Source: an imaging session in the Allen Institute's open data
# At the top of visual cortex, each stimulus has its own few cells, even a blank screen

A typical excitatory neuron at the upper edge of this mouse's primary visual cortex showed no detectable activity for 98% of an hour. It was selective, not unresponsive. Many such cells waited for one three-second passage in a two-minute movie and answered it nearly every time. Others answered only scattered spots, or a grating of one size. A handful were active for minutes on end when the screen was empty. Each change of display largely replaced the active cells, yet the share active at once, averaged over a block, stayed between about 2% and 4%.

The mouse added an experiment of its own. After half an hour of frequent running it sat still for 18 minutes with a shrunken pupil. The cells largely kept their preferences through this quiet spell, but their timing changed in an unexpected way. Responses to a screen-filling grating came 0.1 to 0.2 seconds late, while responses to a small patch of the same grating stayed nearly on time.

## The circuit and the experiment

Layer 2 holds the most superficial excitatory cell bodies of the cortex. From other work, these pyramidal cells combine input ascending from deeper layers with input from their neighbours and with feedback arriving in layer 1, and they pass the result to other cortical areas. They are hard to drive with simple patterns: the share of cells responding to gratings nearly doubles between superficial layer 2 and layer 4 (O'Herron and colleagues, 2020, eNeuro).

This session from the Allen Institute's V1 Deep Dive project followed a 102-day-old female whose excitatory neurons made the calcium indicator GCaMP6s. Six planes, 50 to 130 micrometres deep, were each imaged six times a second. They span the border with layer 1, and detected cell outlines rose from 10 in the top plane to more than 100 in each of the lowest three. The 479 outlines amounted to 366 neurons once cells seen in more than one plane were counted once.

The head-fixed mouse had no task and was free to run. It saw drifting gratings, either filling the screen or confined to a patch, for two seconds each. It also saw sparse noise (scattered light and dark spots), photographs flashed about three per second, a movie, and five minutes of blank screen. Every kind of display except the long blank came once in each half of the session, with 12 photographs in the first half and 118 in the second.

A cell is called active here during a calcium event that rises clearly above its noise, after removing the glow of the surrounding axons and dendrites, the neuropil. Such events probably reflect bursts, and isolated spikes will be missed. There were 9,408 events, against 24 equally large downward deflections. The median cell produced 21, and the median event lasted 3.1 seconds.

## The active cells change far more than their number

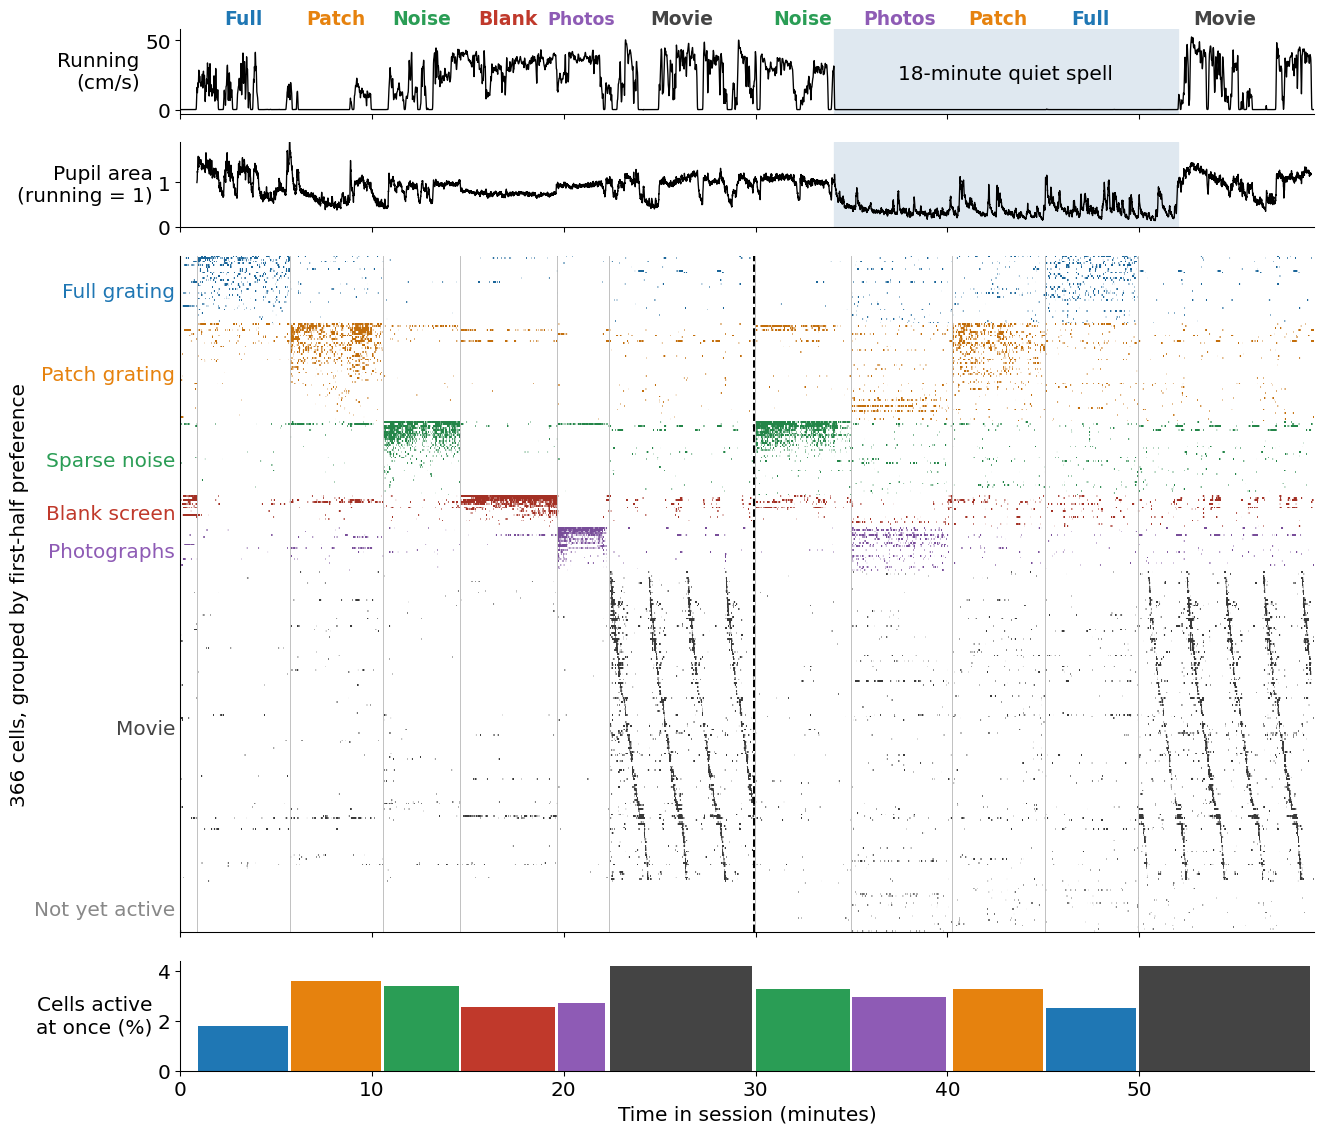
Each row in the figure is a neuron, grouped by the display it preferred before the dashed line, with movie cells ordered by their favourite moment. The right half therefore tests whether the preference lasts. Of 335 cells active in both halves, 73% preferred the same one of the five patterned displays both times (86% of movie cells, 60% of the rest), against 31% expected by chance. Agreement was also 73% between running and sitting still, so locomotion did not create the groups. Over the whole session, the median cell gave 84% of its activity to one kind of display, after allowing for their different durations.

The movie was the favourite of 161 cells. Patch gratings and photographs each claimed 56, full-screen gratings 48, sparse noise 31 and the blank screen 14. Sparse noise revealed a receptive field in only 32 cells, and 20 of those belonged to the noise-preferring group. The groups were intermingled, with neighbours no more likely to share a preference than chance predicts.

Through these exchanges, the average share of cells active at once ranged only from 1.8% for the first full-screen gratings to 4.2% for the movie. The blank screen, at 2.5%, lay inside that range. The larger difference was in how the work was shared. About 35 cells supplied half of all activity during the movie, six did so during sparse noise, and three during the blank.

The groups were not mutually exclusive. Among the most active tenth of the population, 37 cells, two blocks of the same kind shared 15 to 32 members. Two dissimilar patterned displays shared two to nine, against a chance value of four. The two grating sizes shared about ten, and the blank shared about 15 with the mostly empty sparse noise.

A likely mechanism is a high firing threshold combined with inhibition that grows with total excitation, so that only the best-matched cells fire whatever the input. Inhibition was not recorded, and this remains an interpretation.

## Many movie cells answer one passage, almost without fail

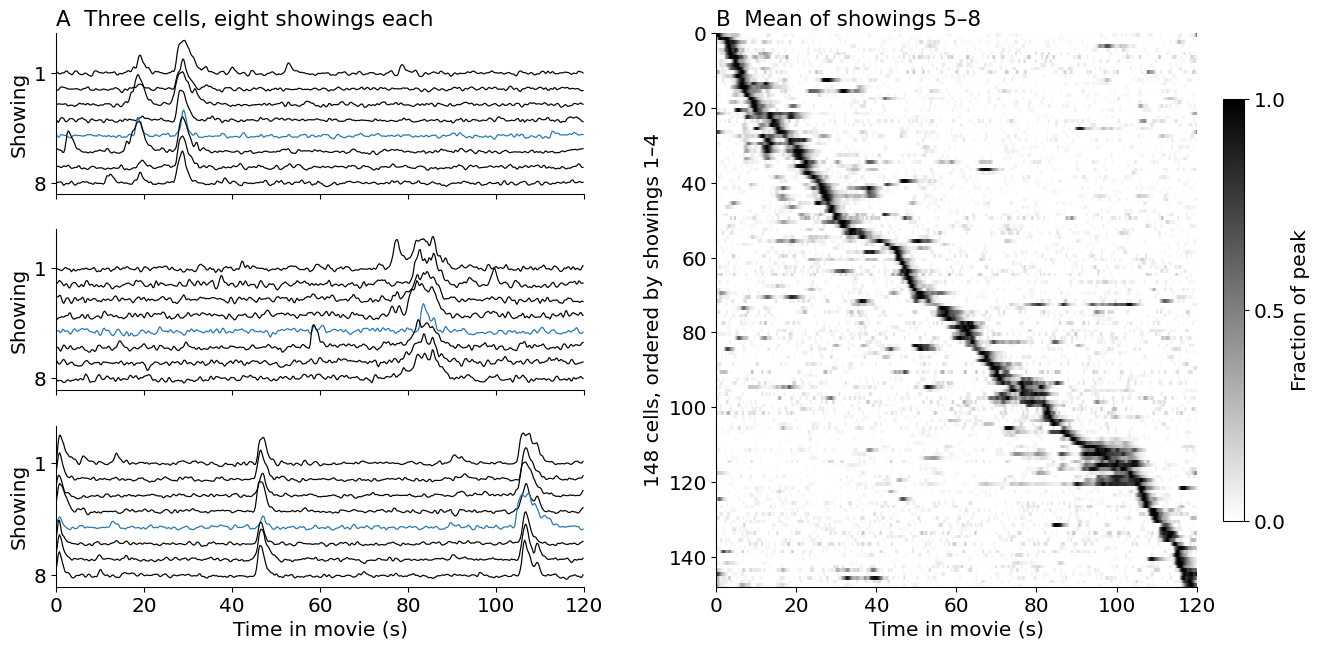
The movie drew repeatable responses from 250 cells, or 68%. In 148 of them, single showings resembled one another closely, with an average correlation above 0.3. Of these, 95 had one main peak in the two minutes and 40 had two. The main peak typically lasted 3.0 seconds, including the indicator's slow decay.

These 148 were active at their preferred moment on 96% of showings, with that moment chosen from the other seven showings; the weaker responders managed only about 20%. At an arbitrary moment the 148 were active 9% of the time. In the 42 minutes without the movie, the median cell among them produced just three events. Their peaks covered nearly the whole film (panel B), and the population's activity on a single showing identified the position in the film to within a second 89% of the time.

Arousal changed the size of these responses more than their occurrence. During the quiet spell, peaks fell to a median 72% of their usual height. Even so, the cells answered their passage 89% of the time on the showing that fell mostly within that spell (blue in panel A).

It would be wrong to conclude that these cells like movies in general. The 37 strongest responders to the first half of the film and the 37 strongest to the second half shared only three members, no more than chance. The movie probably recruits so many cells because it offers many different combinations of shape and motion, each lasting long enough to drive a burst. Only 27 of the 148 were tuned to the gratings, which all drifted at one cycle per second, so those gratings alone would have missed most of these dependable neurons.

## A few cells stay on while the screen is empty

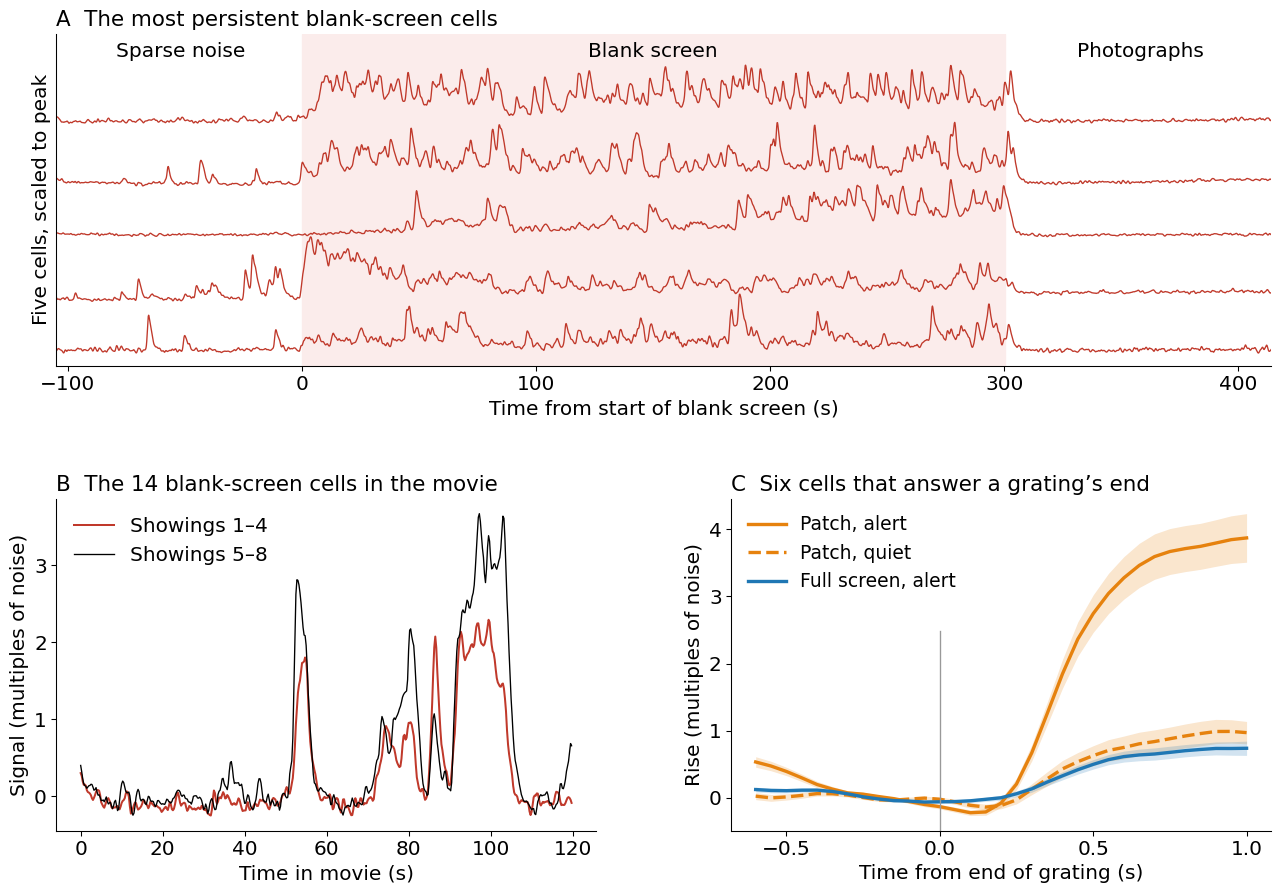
During the five-minute blank the mouse ran almost without pause, and 313 of the 366 cells produced no event. The 14 cells that preferred the blank were active 49% of the time, against 0.7% for the rest. Five were active for 80% to 99% of it, and they fell silent within seconds when the photographs began (panel A). The group did not tire. It was active 45% of the time in the first minute and 59% in the last, although individual cells waxed and waned.

Running does not explain this. When the mouse ran, the same cells were active only 1% to 2% of the time during photographs or full-screen gratings, and about 10% to 20% during sparse noise or patches, which leave most of the screen grey. During a 13-second stretch of grey screen deep in the quiet spell, with the wheel motionless, they were active 38% of the time and the other cells 1%. The long blank appears to have been brighter than the usual grey, since the pupil narrowed and more stray light reached the microscope, but ordinary grey was enough for about half of these cells.

The movie supplied further evidence that they form a functional group. They lay scattered across the field, yet tended to come on in the same few passages (panel B). Their movie responses had an average pairwise correlation of 0.19, against about zero for random sets of 14 cells, and none of 5,000 random sets came close.

Cells suppressed by contrast are known to make up about 1% to 5% of neurons in studies of the visual pathway, and in mouse visual cortex many are inhibitory VIP interneurons (Millman and colleagues, 2020, eLife). The cells here make up 4% and are presumably excitatory. They may receive a steady drive that patterned input normally holds down through inhibition. A reasonable guess is that their movie passages put a featureless surface over their receptive fields, but the movie frames were not available to check. In this population, much of what would be called spontaneous activity came from a few cells for which an empty screen was the best stimulus.

## A few cells fire when a grating vanishes

Strong responses to the end of a grating were rare. Six cells rose when the patch disappeared (panel C above). None was significantly tuned to the grating while it was on, and none rose appreciably on trials with no grating. Three fired promptly, peaking 0.3 to 0.4 seconds after the patch ended. The other three were blank-screen cells, and they built up more weakly and slowly, peaking at about 0.8 seconds.

In these six, chosen for their patch responses, the rise averaged 3.4 times the noise after a patch and only 0.6 after a full-screen grating. A seventh cell did the reverse, rising 2.1 after the full screen and 0.1 after the patch. The response of the six also depended on arousal. It reached 6.4 during running, 2.5 during pauses in the same block, and 0.8 in the quiet spell. The quiet-spell loss remained when trials with similar eye positions were compared, and responses of other cells to the patch's appearance were little changed.

The two speeds suggest two mechanisms: a quick rebound from inhibition in some cells, and a gradual return to blank-screen firing in others. With so few cells, these are guesses.

## Small and large gratings recruit largely different cells

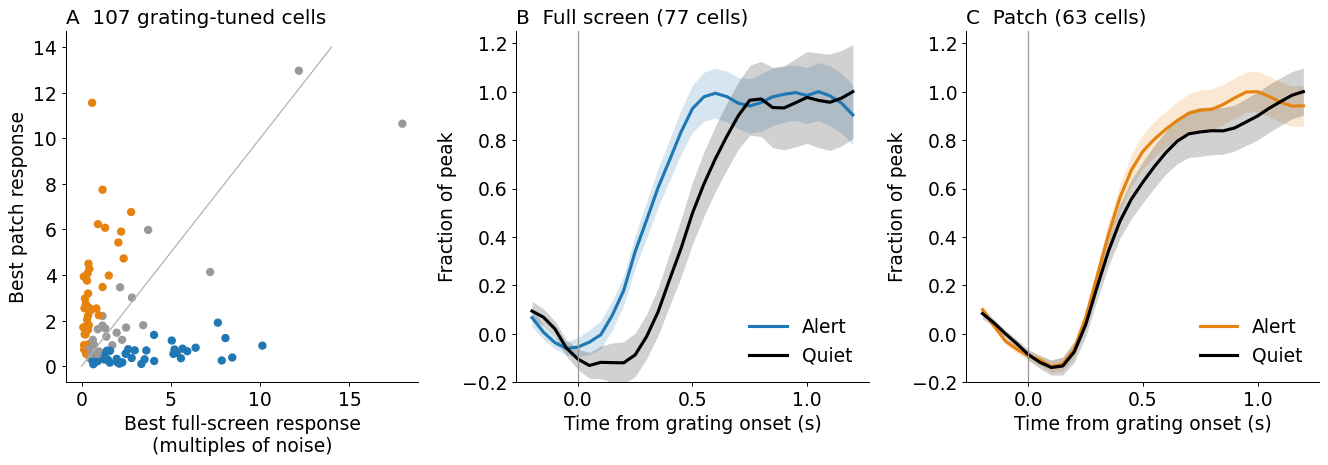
Gratings tuned 107 cells, or 29% of the population: 77 to the full screen, 63 to the patch and 33 to both. Most leaned strongly towards one size (panel A). Thirty-seven (orange) responded at least twice as much to their best patch as to their best full-screen grating, and 40 (blue) did the reverse. A typical patch-tuned cell kept only 28% of its response when its preferred grating filled the screen. A typical full-screen cell kept only 15% when its grating shrank to the patch.

Size preference was a stable trait, with a correlation of 0.81 between the alert and quiet halves of the session. Size seemed to determine whether a cell fired more than what it preferred, since 31 of the 33 cells tuned at both sizes kept their best orientation to within 30 degrees.

The loss of response to large gratings is the familiar surround suppression, which other work links to somatostatin interneurons that pool activity over a wide area and finds weakened by running (Ayaz and colleagues, 2013, Current Biology). The equally large group that needed the full screen is less easily explained. These cells may require excitation gathered from far across the visual field. Some may simply have had receptive fields off the patch, which cannot be excluded because so few fields could be mapped.

## Quiet delays the response to the full screen, but hardly to the patch

In the quiet spell the pupil shrank to 36% of its area during running, and the eye opening narrowed by about a third. Trial-to-trial fluctuations in the neuropil roughly doubled. The mouse was probably drowsy, although no electrical recording confirms it.

Cells tuned to full-screen gratings reached half their response at 0.31 seconds in the early, alert block and at 0.50 seconds in the quiet block (panel B). Of 40 cells with clear responses in both blocks, 32 were later, and the median shift across all 40 was 0.13 seconds. The neuropil slowed too, by about 0.3 seconds. Patch responses, tested minutes earlier in the same quiet spell, slowed by only about 0.04 seconds (panel C). Just 16 of 33 individual cells were later, and the neuropil did not shift.

The delay was not a clock error. Faint screen light reaching the microscope kept the same timing in both full-screen blocks to within 0.02 seconds. The delay also survived matching of eye position, and it followed arousal within each block. The half-rise took 0.29 seconds during running and 0.41 seconds during alert pauses. In the quiet spell it took 0.43 seconds on the trials with the widest pupils and 0.59 seconds on those with the narrowest. This gradation argues against elapsed time as the whole cause, though the two blocks were 44 minutes apart. The mouse ran less in the early patch block, but patch responses took about 0.4 seconds at every pupil size.

Quiet did not shut the circuit down. Tuned cells answered their best gratings at least as strongly as before. More cells produced at least one event, 184 against 102 for full-screen gratings and 205 against 137 for patches, although the newcomers typically fired only once or twice. Which of twelve directions a full-screen grating took could be read from the population equally well, on 47% of quiet trials and 45% of alert ones.

Pupil size is known to track noradrenaline and acetylcholine input to cortex (Reimer and colleagues, 2016, Nature Communications), and visual tuning emerges faster during running (Horrocks and colleagues, 2024, Nature Communications). The dependence on stimulus size is what stands out here. A smaller pupil admits less light and could slow the retina, but that should delay the patch too. One guess is that, at low arousal, a large stimulus first triggers widespread inhibition that excitation must outlast, while a patch recruits too little of it to matter.

## A new display briefly recruits extra cells

In eight of the ten patterned blocks, 1.6 to 2.9 times as many cells were active in the opening seconds as later on. The two exceptions both began late in the quiet spell, and the blank screen produced no such surge. The movie's opening recruited 9% of cells on its first showing and about 5% on repeats, so content alone does not explain this. By contrast, the orientation of the preceding grating had no detectable effect on the overall response to the next, although this test could have missed modest effects.

In the loop of twelve photographs, shown 40 times, 7.0% of cells were active at once on the first pass, though a quarter of these were blank-screen cells still fading. By the fourth to seventh passes the figure was 3.9%, and later it settled at 2.2%. The pupil stayed steady and the mouse ran faster, so fading arousal is an unlikely cause. Depressing synapses or slowly building inhibition could produce the rest of the early fall.

Most of the later fall was probably not adaptation. About 29 seconds into the loop the eye jumped to a new position, and a third to a half of the roughly 30 cells driven by the photographs abruptly lost about 80% of their response. The rest carried on. Nearly two minutes later the eye briefly returned to about its earlier position, and the silenced cells recovered for that pass. Cells this selective can apparently be switched off by a shift of the image on the retina, which in an average looks just like habituation.

## What this session can and cannot say

These results come from one small volume of cortex in one mouse, with one quiet spell. Cells that never lit up were probably not detected, so the true share of active neurons is likely to be lower than reported, and the cells found may be biased towards those with one strong response. Weak firing below the detection limit could also be less selective than the bursts seen here.

Within those limits, the uppermost excitatory cells carried a sparse and often dependable signal. The stimulus chiefly decided which few cells fired, including when the screen was empty. Low arousal did not simply turn them down. It came with weaker responses to the movie and to a patch's disappearance, while responses to full-screen gratings were as strong as before but late.

